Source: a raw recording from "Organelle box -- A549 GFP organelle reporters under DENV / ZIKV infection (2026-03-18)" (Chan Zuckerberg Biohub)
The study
Live human A549 lung adenocarcinoma cells, each well carrying one GFP-tagged organelle marker, were imaged in 3D every 6 h on a spinning-disk confocal in two uninfected wells, one Dengue-virus well and one Zika-virus well per marker.

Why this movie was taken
It is one field from the Dengue well (C5) of the ATP1B3 set (9 Dengue, 8 Zika and 16 control fields), collected to follow organelles during infection; nobody chose it for what it shows. Left: GFP-tagged ATP1B3, a plasma membrane marker, as a maximum projection that may not span the whole cell depth (gamma 0.7, fixed contrast, brightest parts can saturate). Right: label-free phase reconstructed from brightfield, one plane. There are four frames, at 0, 6, 12 and 18 h after the first; filming began a few hours after virus was added, and the dose is not given. 0.353 µm per pixel. No channel shows which cells are infected. Cells can move, divide or detach unseen between frames. Bleaching, drift and focus are uncorrected. Fields of one well may overlap and are not independent replicates.

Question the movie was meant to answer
Do the distribution or brightness of ATP1B3-GFP, or the shape and number of the cells, change over 18 h in a Dengue-virus well, and does any change differ from that in uninfected wells?

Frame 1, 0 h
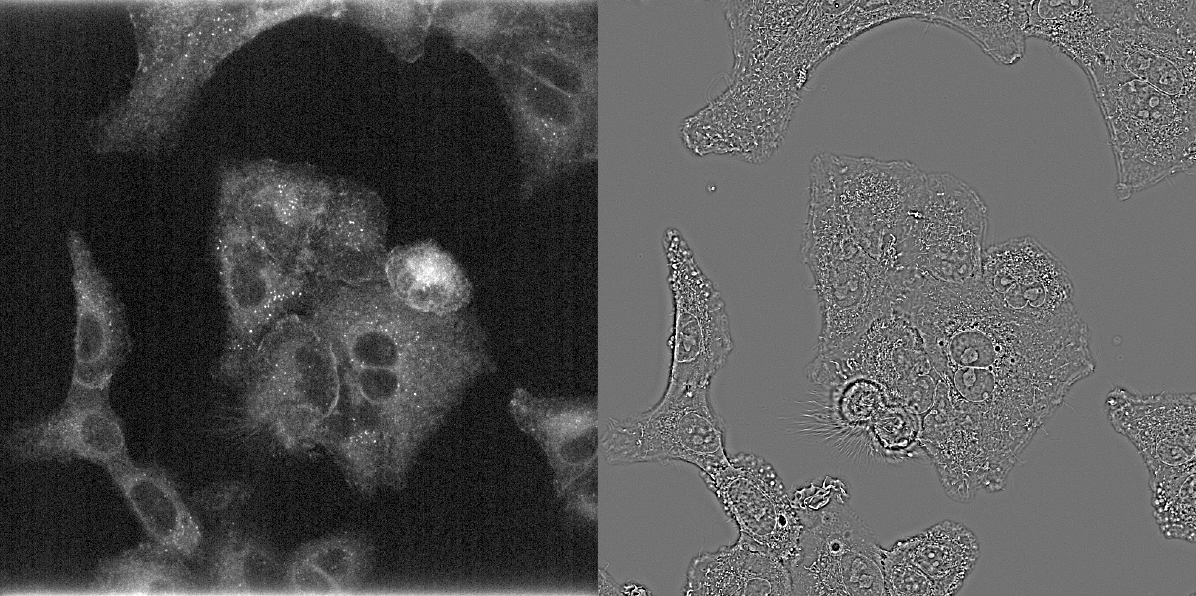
These are A549 lung epithelial cells carrying GFP on ATP1B3, the β3 subunit of the Na⁺/K⁺-ATPase. From other work, β subunits pair with the catalytic α subunit in the ER, and the mature pump travels through the Golgi to the plasma membrane, where it exports sodium, imports potassium and cycles through endosomes. Dengue virus enters by endocytosis, then replicates on remodelled ER, so infection could alter pump synthesis, delivery or turnover. The movie asks whether it does, without showing which cells are infected.

The cells are mostly well spread, in islands with open substrate between them. ATP1B3 lies as a diffuse haze over the flat cells, with lines at some cell borders, rims around dark nuclei (probably an ER pool) and scattered puncta, probably endosomes or other carriers. Two nuclei lie side by side with a bright line between them, so this is either a binucleate cell or two closely apposed cells. One compact cell at the island's edge is much brighter, perhaps because more membrane is stacked through its thickness. In phase, a rounded pair with radiating fibres is probably finishing division, its fibres still attached to the substrate. Nothing here is clearly viral damage; this is a baseline only a few hours after virus was added.

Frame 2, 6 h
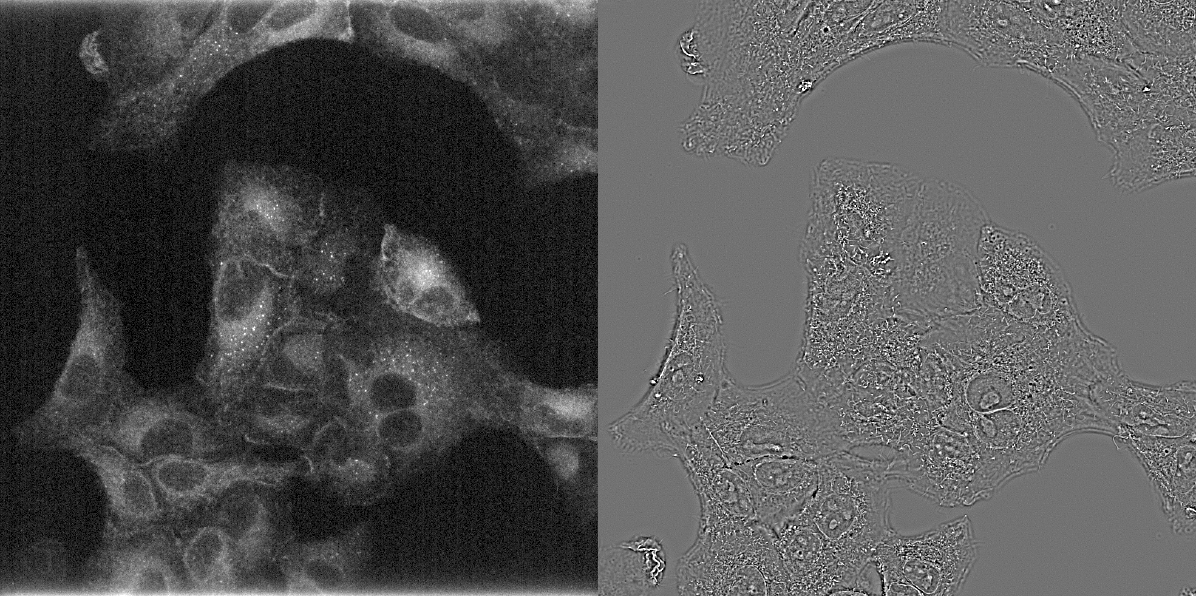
The islands are joining into a more continuous sheet, as A549 cells spread and migrate into open substrate. The central island now meets the elongated cells on its left and a cell on its right, and the upper colony's concave front has advanced about 8 µm at its apex, absorbing a cell that protruded from it. The rounded pair is gone and flat cells occupy its place; they are probably its daughters, respread after division, though the 6 h gap hides the link. ATP1B3 now marks more thin lines between the crowded cells, probably where apposed or overlapping membranes put more pump in the light path, although a focus shift could also sharpen them.

The brightest cell has drawn out into a polygon. Its bright footprint has grown only about a tenth and its ATP1B3 has dimmed by about a fifth, yet it still outshines its neighbours, especially beside its nucleus. Greater thickness and higher expression therefore both remain possible; in uninfected wells too, cells of one field differ widely in ATP1B3 brightness. The two apposed nuclei persist, favouring a binucleate cell. Puncta remain clustered near nuclei.

Compact clumps at the upper and lower left may be dying cells or remnants, but nothing ties them to Dengue. Cells look adherent and are covering more substrate, and average ATP1B3 over the cells is only about 5% lower, so there is no clear loss of pump.

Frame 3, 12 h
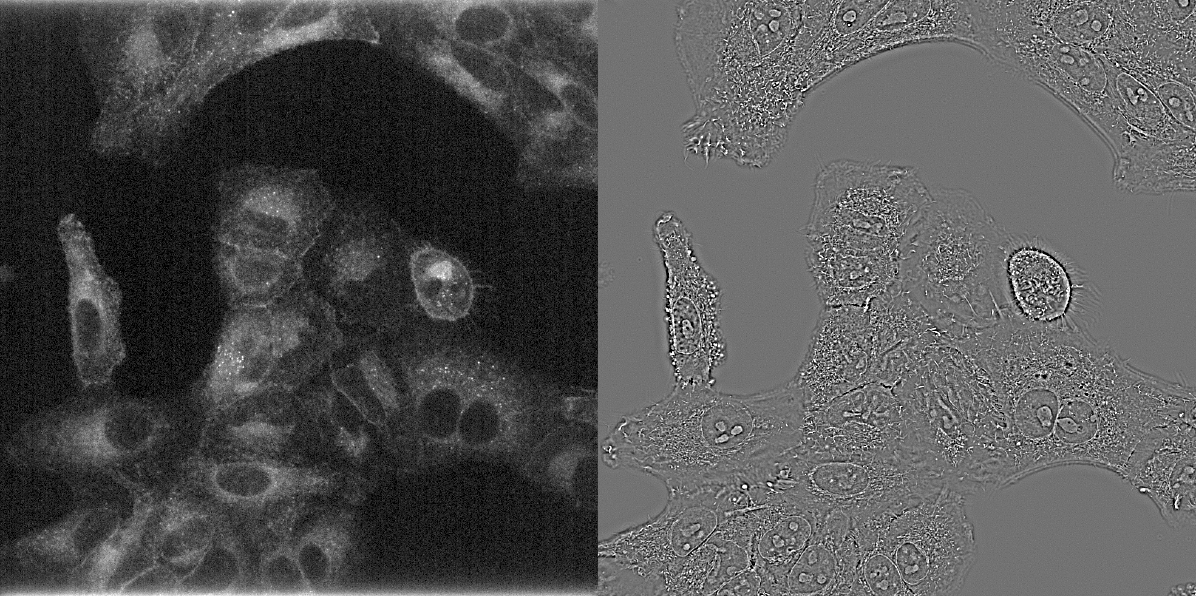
The brightest cell has pulled in its spread edges and rounded up. ATP1B3 now rims it, and thin fibres, probably retraction fibres, still tether it to the substrate. Rounding into division is possible, but no chromosome plate or cleavage furrow is visible. It also keeps a compact ATP1B3 patch, probably Golgi or recycling membrane, which mitotic cells usually disperse. Early mitosis, stress or the start of detachment therefore all remain open, and Dengue infection cannot be assigned.

The elongated cell at the left has also contracted, narrowing its contact with the island and roughening its edge; its stronger ATP1B3 signal probably reflects greater thickness. Elsewhere the sheet continues to consolidate: cells have closed the small gap below the central island, and the two apposed nuclei persist, now side by side. ATP1B3 puncta still cluster near nuclei, while some border lines are fainter or rearranged, perhaps through movement or focus. Most cells remain spread, without a shared loss of pump.

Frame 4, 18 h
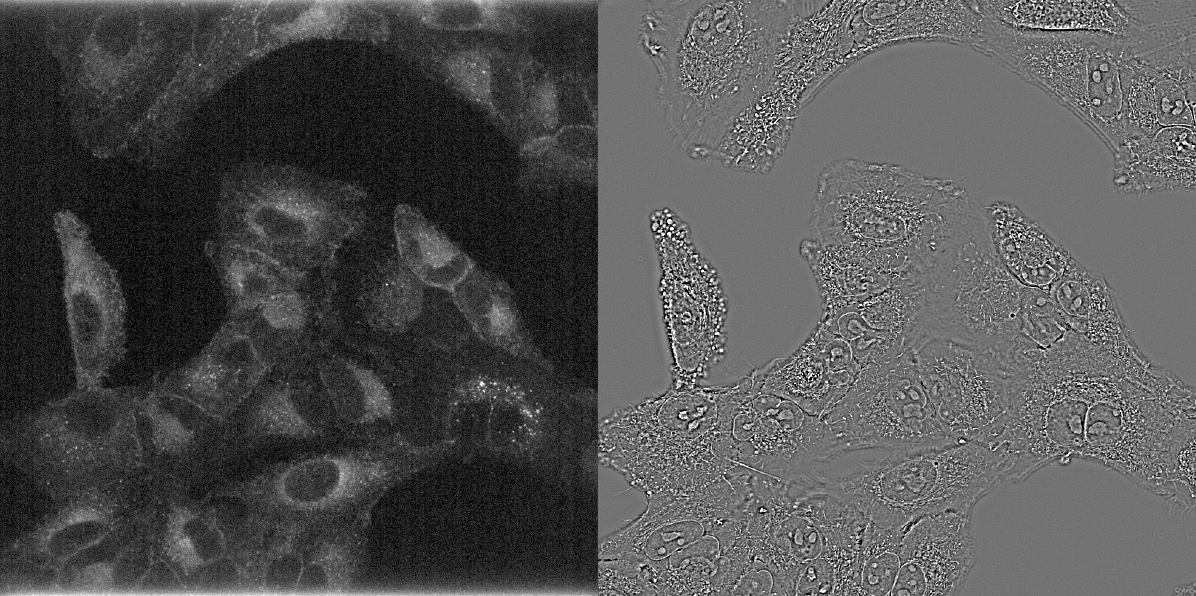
ATP1B3 has dimmed across most of the field: averaged over the cells it is nearly a fifth lower than at 12 h, with the borders and perinuclear haze no sharper or blurrier. Less pump may be made, more degraded, or the same amount spread thinner as cells cover more substrate; bleaching or illumination could also contribute. No virus is reported, so Dengue is only a candidate.

The bright cell that rounded up has probably divided. Two flatter cells now occupy its place, sharing a strong ATP1B3 border, each with a nucleus toward that border and a compact ATP1B3 patch, probably Golgi or recycling membrane, on the far side. This near-mirror arrangement suits recent daughters. The 12 h rounding now looks more like mitosis than death, though division itself went unseen. Their patches are dimmer than the parent's, partly with the general fade.

In the centre, two adjacent nuclei carry ATP1B3 on opposite sides, but at least one such cell was already there at 12 h, so they may be neighbours brought together by crowding. The contracted left cell has broadened slightly and is still attached by a neck of only about 10 µm; its surface is covered in blebs, so contraction, stress or early detachment remain open.

In the binucleate cell, ATP1B3 puncta are brighter and coarser, gathered beside the nuclei, while its haze fades about as much as the field's. Pump may be accumulating in endosomes or lysosomes, but focus could contribute. This coarsening is clearest in one cell and cannot be assigned to Dengue.

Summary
ATP1B3 is the β3 subunit of the Na⁺/K⁺-ATPase. From other work, β subunits help the pump leave the ER and reach the plasma membrane, where it maintains the sodium and potassium gradients and cycles through endosomes (PMC8192048). Here ATP1B3 appears at cell borders, around nuclei and in puncta, so the marker probably reports both surface pump and pump in transit.

At 0 h, A549 cells form separate islands, one bearing a rounded pair that is probably finishing division. By 6 h that pair is gone, flat cells fill its place and the islands have joined. At 12 h the brightest cell has rounded up, rimmed by ATP1B3 and tethered by fibres, while the elongated left cell has contracted. By 18 h two flatter cells share a strong ATP1B3 border where the rounded cell stood, so it probably divided. The left cell stays attached by a narrow neck and blebs. In the probable binucleate cell, ATP1B3 puncta have become coarse and bright beside the nuclei, and ATP1B3 has dimmed over most of the field.

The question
Cell shape and arrangement change: islands merge (0 to 6 h), a cell rounds and is probably replaced by two (12 to 18 h), and cells cover about a third more substrate by 18 h. There is no common shift into puncta and no widespread detachment. Brightness does change: averaged over the cells, ATP1B3 falls to about 95%, 87% and 71% of its starting level at 6, 12 and 18 h. Until 12 h a few conspicuous cells account for most of the fall; after that it is shared.

Two other fields of this Dengue well fall to about 67%, while three fields from two uninfected wells end at 94 to 109%. Spreading alone does not explain this, because control cells spread too: their total signal rises by a third to a half, whereas the Dengue fields end about a tenth below their start. So this Dengue well differs from these controls in ATP1B3 level, but not clearly in cell shape or in widespread loss of cells. It is one well whose fields may overlap, so a well-level difference in culture, illumination or focus is not excluded, and no cell can be called infected.

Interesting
1. ATP1B3 fails to keep pace with spreading in the Dengue well. In other work Dengue represses host translation, in A549 cells too, and in Huh7 cells measurably by 18 h after infection at a high dose (PMC5225315), so reduced pump synthesis is a plausible guess; faster turnover is another. The dimming is clear, its cause is not. Viral-antigen staining of the same cells, a pulse label of new ATP1B3 and more wells would test it.

2. Coarse puncta gather in one probable binucleate cell at 18 h. Pump may be entering late endosomes or lysosomes. The change is fairly clear, its cause uncertain, and a binucleate cell in another field of this well has perinuclear puncta from the start. Lysosome markers and full z-stacks would test this.

3. The probable daughters at 18 h carry ATP1B3 patches on opposite sides, away from their shared border; the rounded parent kept a patch at 12 h. This could reflect mirrored Golgi or recycling membrane after division. I am moderately confident in the pairing, less in the organelle. Imaging every few minutes with a Golgi marker and a DNA dye would test it.

4. The upper colony's smooth, concave edge advances about 8 µm at its apex by 6 h, then holds nearly still to 18 h. In other epithelia concave edges move by a contractile actin purse string rather than by crawling (PMC12527913); a cable anchored at its ends may balance spreading here, which is a guess. Actin and myosin imaging, laser cutting or myosin inhibition would test it.

